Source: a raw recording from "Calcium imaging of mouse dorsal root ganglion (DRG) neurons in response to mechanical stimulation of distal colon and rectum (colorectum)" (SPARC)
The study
The authors record calcium signals from mouse dorsal root ganglion (DRG) neurons, ex vivo and still connected to the distal colon and rectum, to characterize how colorectal afferents respond to mechanical and chemical stimuli and where their cell bodies lie in thoracolumbar and lumbosacral ganglia.

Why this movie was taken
It is one recording of many, across animals, ganglia and stimuli, and was not chosen for what it shows. It is the L1 DRG of mouse 20200129 (female, 15.5 weeks, saline group). The stimulus, read from the file name, is probably graded colorectal distension (steps from 15 to 60 mmHg); onset times are not recorded. VGLUT2 sensory neurons express GCaMP6f (brighter when calcium rises); only a small share of a ganglion's neurons serve the colon. Top: widefield fluorescence, reduced in size. Bottom: the same field, aligned, showing each spot's rise over baseline relative to its surroundings (black none, white 4%), lightly smoothed in space and time; it hides whole-field changes, and focus shifts, movement or debris can light it up. Rings or crescents there during tissue shifts are probably dust. One contrast is used throughout. 175 frames, 0 to 34.8 s, one in 12 of 2100 kept, so brief events can be missed. Scale not recorded; the record's frame rate does not fit this file.

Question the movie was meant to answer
Does calcium change in any neurons of this ganglion during the recording, and if so, which, when and how?

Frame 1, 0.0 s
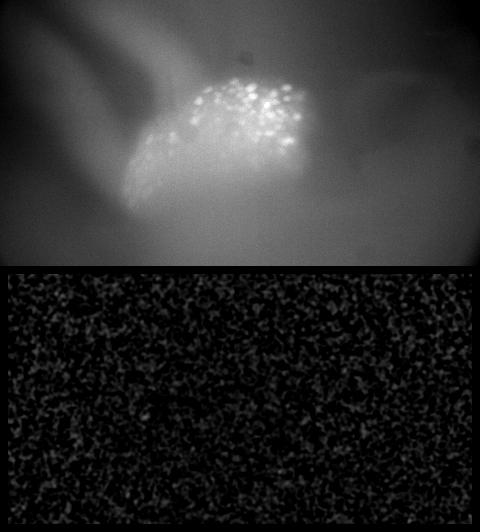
The L1 dorsal root ganglion houses the cell bodies of sensory neurons whose single axon splits, one branch running to peripheral tissue and the other into the spinal cord. In colorectal afferents, stretch of the gut wall opens mechanically gated channels at the endings. If the depolarization is large enough, spikes travel toward the cord and also invade the soma, where voltage-gated channels admit calcium and GCaMP6f brightens. Filling the colon in pressure steps should therefore show which somata belong to stretch-sensitive afferents, and at what pressure each is recruited. Most neurons here serve skin, muscle or other organs and should stay silent.

At the start the ganglion looks quiet. Dozens of VGLUT2 neurons stand out as round somata, crowded and bright at one end, sparser and dimmer toward the tapered end, beside pale bands that are probably nerve or root. Their resting brightness probably reflects indicator level, baseline calcium and depth in focus, so a bright cell is not necessarily a firing one. Relative to baseline, nearly everything is at noise level. One faint spot among the dim somata of the tapered end rises slightly above it; it could be a neuron with mildly raised calcium, but one frame cannot separate that from noise or a small focus shift.

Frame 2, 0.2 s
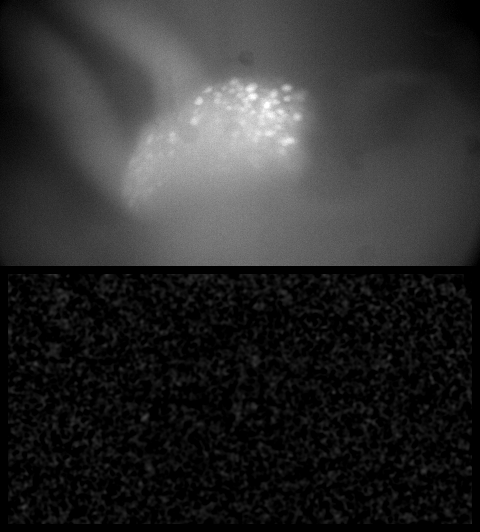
The ganglion stays quiet: no neuron starts a new calcium rise over these 0.2 s, and the VGLUT2 somata keep the same relative brightness in both the crowded and the tapered end. In earlier recordings of this kind a single spike usually lifted somatic GCaMP6f by more than 3%, and the signal took one to two seconds to return to baseline [PMC6513768]. A strong response beginning now should therefore be starting to show. Its absence suggests that no strong afferent volley is reaching these cell bodies, although spikes in deep or blurred cells could fall below the noise.

The faint spot among the dim somata of the tapered end is still there, in the same place but already weaker, falling from nearly one percent to about 0.7%. Smoothing in time links neighbouring frames, so its persistence is weak evidence. It could be a neuron that fired just before recording began and is now clearing its calcium, or a small focus difference at a soma edge.

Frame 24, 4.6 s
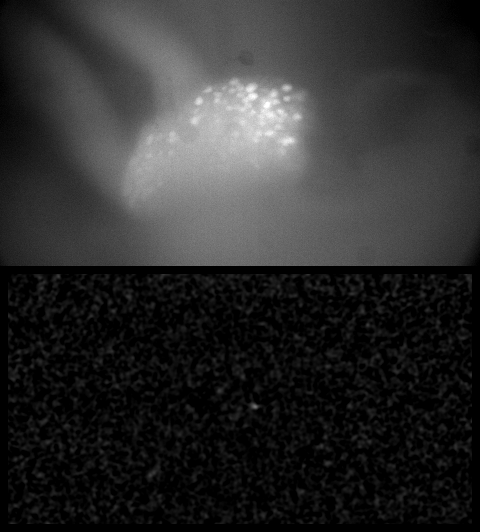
One neuron at the lower border of the crowded somata carries a small but lasting calcium rise, the clearest signal so far. It is already slightly raised at the start, reaches about one percent near 1 s, sags a little at 1.8 s, peaks near 3.2 s and still stands at about one percent at 4.6 s. The spot is compact and overlies a soma, and the tissue lies still throughout, so noise and sideways movement are poor explanations. Low-rate ongoing firing, each spike adding calcium before the last is cleared, would fit. Because the rise was under way when recording began and nothing marks a stimulus, there is no reason to call it a response to distension.

Two fainter spots toward the tapered end come and go with partly different timing, one peaking near 2.2 s and again at the end, the other at 2.4 and 4.0 s. They may be separate, sparsely firing neurons, but no bright soma is resolved at either. The spot seen at the start in the tapered end fades within about 1.4 s, as a clearing calcium transient would. Other somata stay at baseline.

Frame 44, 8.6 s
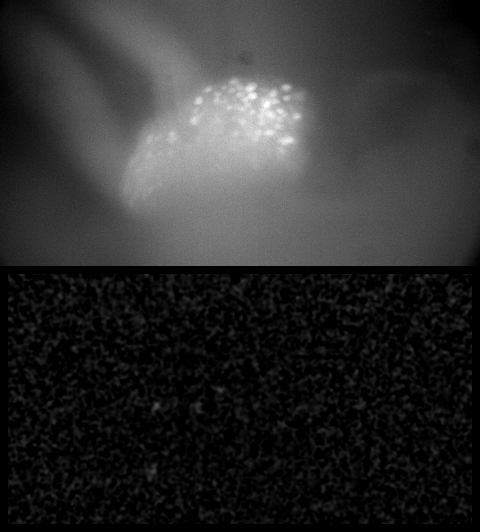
A neuron among the dim somata of the tapered end begins to take up calcium just after the ganglion is tugged sideways. At about 5.1 s the whole ganglion jumps by a small fraction of a soma's width and stays displaced; the colon is still attached through its nerve, so this is probably the first distension step pulling on the preparation. The tapered-end spot lifts from 5.4 s, reaches about one percent by 7.4 s, dips at 8.2 s and recovers by 8.6 s. It keeps climbing for two seconds after the tissue has settled, so the jump itself does not explain its course. Spikes arriving faster than calcium is cleared would fit, though a slower focus change remains possible.

The lower-border neuron behaves differently. Its rise predates the jump, holds near one percent to about 7 s and then fades to a third of that by 8.6 s, so distension did not start it; its ongoing firing has probably slowed. A neighbour toward the tapered end peaks at 6.8 s and is gone by 8.0 s, the rise and faster-than-step decay of a brief burst. The crowded bright somata show no coordinated rise.

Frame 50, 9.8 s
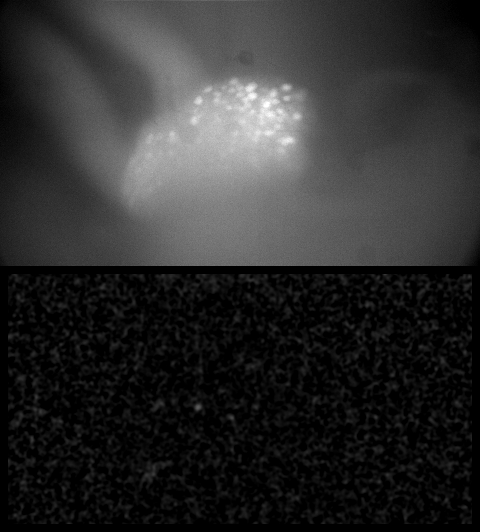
The tapered-end neuron keeps a raised, uneven calcium level while the ganglion remains displaced, probably by the first distension step. Its signal peaks at about one percent near 9.4 s and falls to half of that by 9.8 s. Fluctuation over a second or so fits irregular spikes, each followed by clearance.

A small spot in the sparse stretch between the crowded and tapered ends strengthens steadily, reaching about one percent by 9.8 s as the tapered-end cell wanes. It may be a deeper neuron starting to fire. However, it sits at the edge of a round dark shadow, probably dust that does not travel fully with the tissue, and its climb began well after the tissue had moved. Their opposite trends argue against one shared movement, and the somata are no softer at either end, so a general loss of focus is not the cause.

A third, diffuse patch at or beyond the ganglion's lower edge peaks near 9.2 s with no distinct soma, and is probably not a neuron in focus. The crowded bright somata stay at baseline, so no group of colorectal afferents is recruited together.

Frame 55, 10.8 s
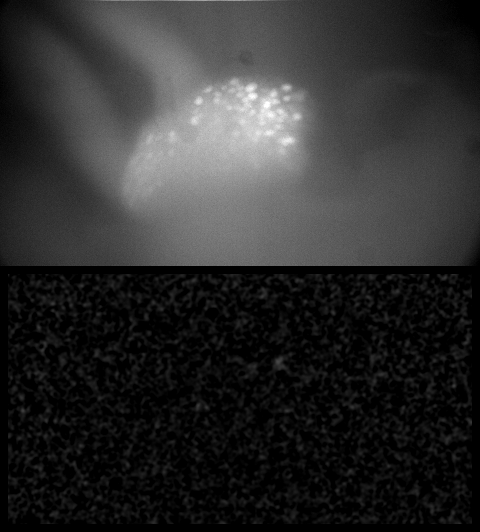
One neuron among the crowded bright somata starts to take up calcium as the first presumed distension step is let off. From 10.0 s the ganglion drifts back toward its resting position, about five seconds after it was displaced, which matches the 5 s pressure steps this preparation was used with before [PMC6513768]. The crowded-end spot emerges at 10.4 to 10.6 s and nears one percent by 10.8 s. Spikes invading this soma would open its calcium channels and give such a rise. It begins during release, so stretch onset did not trigger it, and because bright packed somata turn small shifts into false local rises, movement is a real alternative here.

The tapered-end neuron falls to baseline over the same second, clearing its calcium as the presumed stretch is removed. That is what a stretch-sensitive afferent should do, but one cycle cannot establish it. The sparse-stretch spot drops to a little over half its peak but is not lost, and the diffuse patch at the lower edge fades. No group of neurons rises together.

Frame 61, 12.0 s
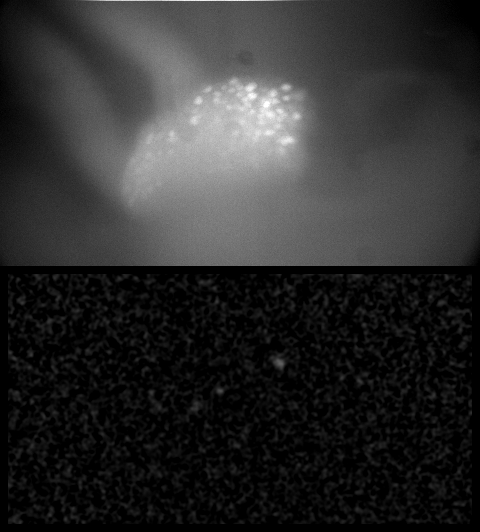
The neuron among the crowded bright somata now holds a small, sustained calcium rise. Its signal becomes compact and about soma-sized by 11.0 s, dips slightly near 11.4 s and reaches about 1.3% at 11.8 s. The fainter patch beside it fades, so the change looks more like one cell than a shift of the packed group. A quick small rise followed by a plateau would fit low-rate firing, in which each spike's calcium entry roughly balances clearance. The spot lies in a dim gap between bright somata, so the source would be a fainter or deeper cell, and bright edges nearby keep movement possible.

At about 11.5 s the ganglion jumps again in the same direction, probably the second distension step. The crowded-end rise was already at full height half a second before, so this step did not start it. The tapered-end neuron does the opposite: silent at 11.2 to 11.4 s, it begins to rise at 11.8 s and is clearly up by 12.0 s, following a displacement for the second time. Two weaker spots toward the sparse stretch flicker; one sits beside a dark shadow, probably dust, so neither is convincing.

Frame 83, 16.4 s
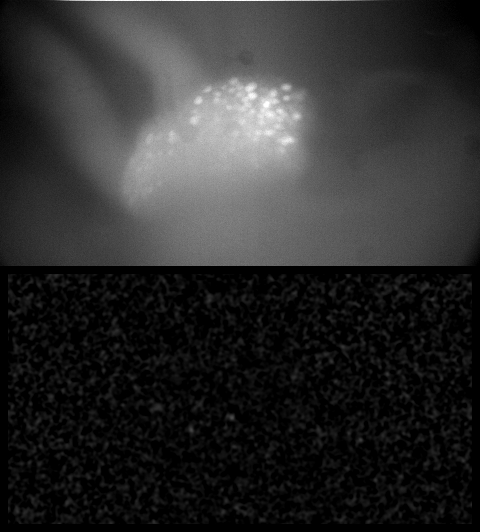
The tapered-end neuron gives its strongest calcium rise so far during the second presumed distension step. Its signal climbs to about 1.4% at 12.6 s, roughly a second after the tissue was displaced, then subsides into weaker waves near 14.0, 15.2 and 16.2 s while the displacement holds. A brisk early rise followed by lower, irregular activity would fit an afferent that fires most at the start of stretch and then adapts. It is still one cell at one or two percent, well below a strong burst, and a focus change is not fully excluded, although neighbouring dim somata do not change with it.

The crowded-end neuron dips at 12.6 to 12.8 s, recovers by 13.6 s, weakens at 14.2 s and is back at baseline by about 15.0 s, while the ganglion is still displaced. If this was calcium, the cell fired for roughly four seconds with no relation to either edge of the step. A spot below and beside the crowded somata, the same neighbour that flashed near 6.8 s, swells again to nearly one percent at 16.2 s. Its return to one place favours a real, intermittently active cell, with no link to step onset.

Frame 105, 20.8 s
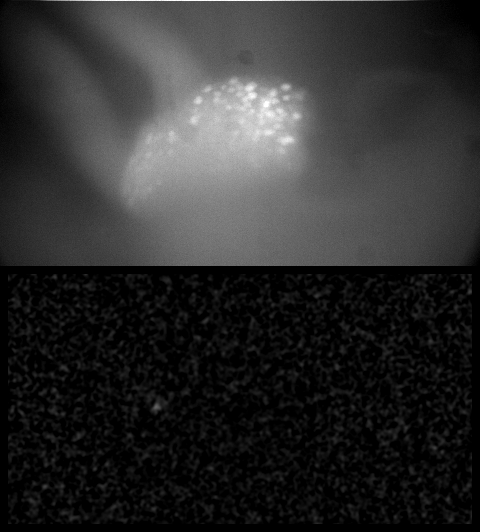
The tapered-end neuron again loads calcium after the ganglion is displaced. The tissue relaxes between about 16.5 and 17.8 s and the cell falls to baseline with it; at about 18.0 s the ganglion jumps once more, further than before, probably the third distension step. The cell is only faintly up at first, rises clearly from 19.2 s and reaches about 1.1% by 20.8 s. This is the third rise to follow a displacement, which makes a stretch-evoked response the leading reading, though the delay is longer this time. A few spikes arriving faster than the soma clears their calcium would give such a slow climb; a strong burst should rise faster and higher.

The somata at both ends stay equally sharp, and dim neighbours do not change, so a tilt or general refocus is a weaker explanation. The neuron among the crowded bright somata flashes briefly to about 0.6% near 17.4 s, during release, then stays silent through the new step. The other crowded neurons remain at baseline, so at most one cell appears linked to distension and there is no group recruitment.

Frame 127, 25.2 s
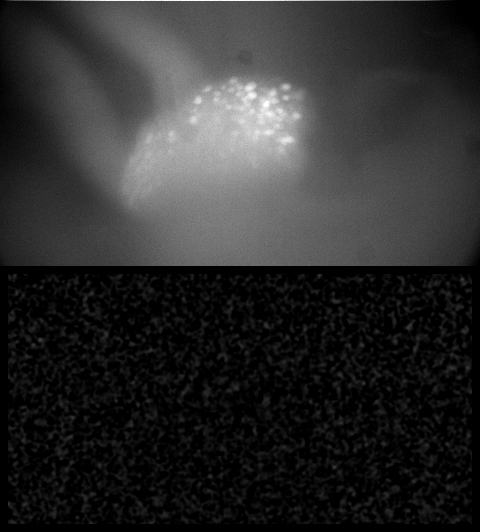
The tapered-end neuron clears its calcium before the third presumed distension step ends. Its signal falls from about 1.1% at 20.8 s to under half by 21.6 s and to baseline by 22.4 s, while the ganglion stays displaced to about 23.0 s. A decline over a second and a half is close to the time somatic GCaMP6f takes to recover in these neurons [PMC6513768], so it fits spiking that stopped, perhaps through adaptation. The calcium signal is therefore not simply following tissue position. It flashes once more near 23.2 s, as release begins, and is gone by about 24 s.

A weak spot in the sparse stretch appears with that flash, and another rises near 21.2 s and lingers at about half a percent or less, close to noise; neither has a clear soma. At about 24.6 s the ganglion jumps furthest of all, probably the fourth step, yet by 25.2 s no neuron has risen convincingly. The crowded bright somata, including the earlier candidate, stay at baseline. The remaining visible cells may serve other targets, or colorectal afferents may lie out of focus.

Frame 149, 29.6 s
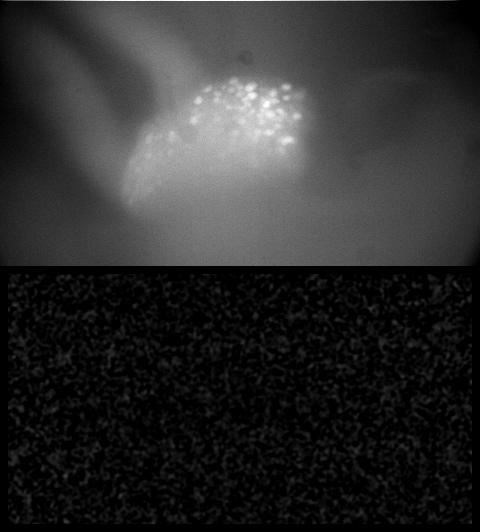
The tapered-end neuron rises only briefly after the largest displacement, presumably the highest pressure step. It reaches about 0.6% at 25.6 s and is gone by 26.2 s, then stays silent while the ganglion remains displaced to about 29.3 s. A second spot, in the sparse stretch and active earlier in the recording, rises to about 0.7% at 25.8 s and fades by 26.4 s; a third, fainter one in the tapered end joins them. A few near-synchronous spikes could do this about a second after a new stretch, but the patches look diffuse and share their timing, so a small focus change as the tissue settles is as likely.

A response that shrinks as the presumed pressure rises is not what a graded stretch receptor should give. The cell may have adapted over repeated steps, or its link to distension may be weaker than the first three steps suggested. The same mismatch counts against a movement artefact, which should be largest here. Another weak spot in the sparse stretch hovers at up to about 0.6% without a transient's shape. The crowded somata stay at baseline, with no group recruitment.

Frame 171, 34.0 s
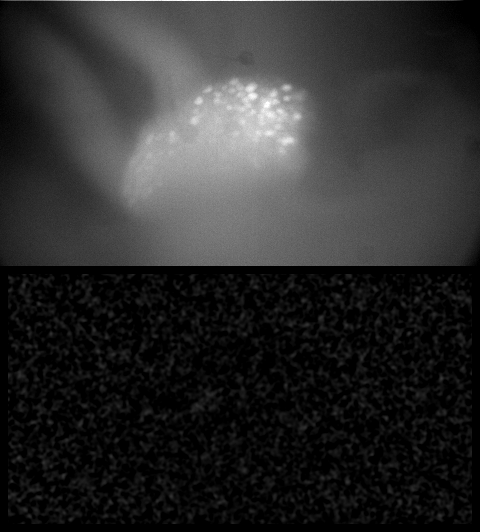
A spot below and beside the crowded somata gives a short calcium-like transient after the last presumed distension step is released. The ganglion slides back from about 29.3 s and most of the way by 31 s. The spot appears at 30.8 s, reaches about 1.1% at 31.2 s and has largely faded by 32.0 s, with a weaker return near 32.4 s. It is the place that flashed near 6.8 and 16.2 s, so it is probably an intermittently firing neuron, dim or deep enough that its soma is not resolved. Its three flashes fall early in one displacement, at the end of another and after the last, so they do not follow distension.

The spot in the sparse stretch also returns, for under a second around 30.6 s, and broadens into a diffuse patch by 34.0 s. It lies at the edge of a dark shadow while the tissue is moving, so tissue sliding beneath dust remains at least as likely as spiking. The tapered-end neuron, the one that had risen after displacements, stays at baseline now that the tissue is back near rest. The crowded bright somata are silent too.

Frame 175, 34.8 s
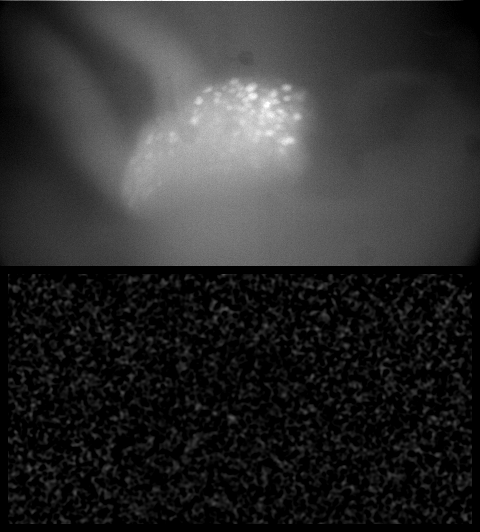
The intermittent spot below and beside the crowded somata flashes again as the recording ends. It emerges at 34.4 s and stands at about 0.9% at 34.6 to 34.8 s, in the place that flashed near 6.8, 16.2 and 31.2 s. A dim or deeper neuron firing a few spikes now and then would explain the repeats, but no distinct soma is resolved and the movie stops before any decay. The sparse-stretch spot sharpens slightly too, still beside its dark shadow, so dust or movement remains likely. Speckle strengthens at 34.8 s even outside the ganglion, so it is not neuronal; probably fewer frames enter the smoothing at the end.

Overall, a few spots show rises of one or two percent. Four displacements of the ganglion, each about five seconds long and each larger than the last, probably mark the distension steps. Only the tapered-end neuron rose after them, clearly in the first three and briefly in the fourth. It is a tentative stretch-sensitive afferent; the crowded-end cell of about 11 to 15 s rose between steps and is not. No group of afferents was recruited.

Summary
The L1 ganglion holds the cell bodies of VGLUT2 sensory neurons. In those serving the colon, stretch of the gut wall should open mechanically gated channels and start spikes. Spikes that invade the soma admit calcium, which brightens GCaMP6f until pumps and exchangers clear it.

Here most of the ganglion stayed silent for 34.8 s. The tissue itself shifted four times, from about 5.1 to 10, 11.5 to 16.5, 18.0 to 23 and 24.6 to 29.3 s, each shift larger than the last. This matches four 5 s steps of 15 to 60 mmHg used earlier in this preparation [PMC6513768], so the shifts probably mark distension. A neuron in the tapered end rose by one or two percent in the first three, fell to baseline between them, and gave only a brief rise in the fourth. A neuron at the lower border of the crowded somata was active from the start and faded by about 9 s. One among the crowded bright somata rose from 10.4 s, as the first step was released, and was back at baseline by 15.0 s, with a short flash near 17.4 s. A spot beside the crowded somata flashed near 6.8, 16.2, 31.2 and 34.8 s. No group was recruited together.

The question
Yes, tentatively: calcium probably changes in a few neurons, weakly, with no strong or coordinated response. The best candidate for a distension response is the tapered-end neuron, peaking at 7.4 to 9.4, 12.6 and 20.8 s, each time after a shift, while neighbouring dim somata did not change. In a second distension run of this ganglion at another focal depth, the same place rose clearly with the first two shifts and weakly with the third. The crowded-end and lower-border cells began outside the steps, so they look spontaneous. The frames at 12.0 and 20.8 s show the crowded-end and tapered-end candidates; 25.2 s shows a quiet state. Stimulus times are inferred, not recorded. Signals are below the 3% per spike reported in earlier work [PMC6513768], probably because the cells are dim or blurred, or because some changes are not spikes. Silence elsewhere does not prove insensitivity: whole-field changes are hidden, and brief or out-of-focus activity could be missed.

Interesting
1. The tapered-end neuron rose less in the fourth, largest step than in the first three. A movement artefact should have grown, but so should a graded stretch response, so adaptation is a guess. It also rose soon after the tissue first moved in a shear-flow recording, as an afferent sensitive to both stimuli would. Confidence is moderate that it is step-related, low on its class. Repeating steps in reversed order with logged pressure, and retrograde labelling from the colon, would test this.

2. The spot beside the crowded somata flashed at least four times in one place, without following the steps, and also flickers in the ganglion's other recordings. It could be a deep, spontaneously active neuron. Confidence is moderate that it is real, low that it is a colorectal afferent. Confocal or two-photon imaging at several depths would show whether a cell lies there, and all 2100 frames would show whether each flash rises like a spike.

3. Resting fluorescence is higher in the crowded somata than in the tapered end throughout, yet the best candidate lies among the dim ones. I am confident of the difference, not its cause: depth, indicator level, baseline calcium or neuron type could contribute. A depth stack, a calcium-independent excitation wavelength and later subtype staining would separate these, and high-potassium depolarization would test whether both groups can respond.

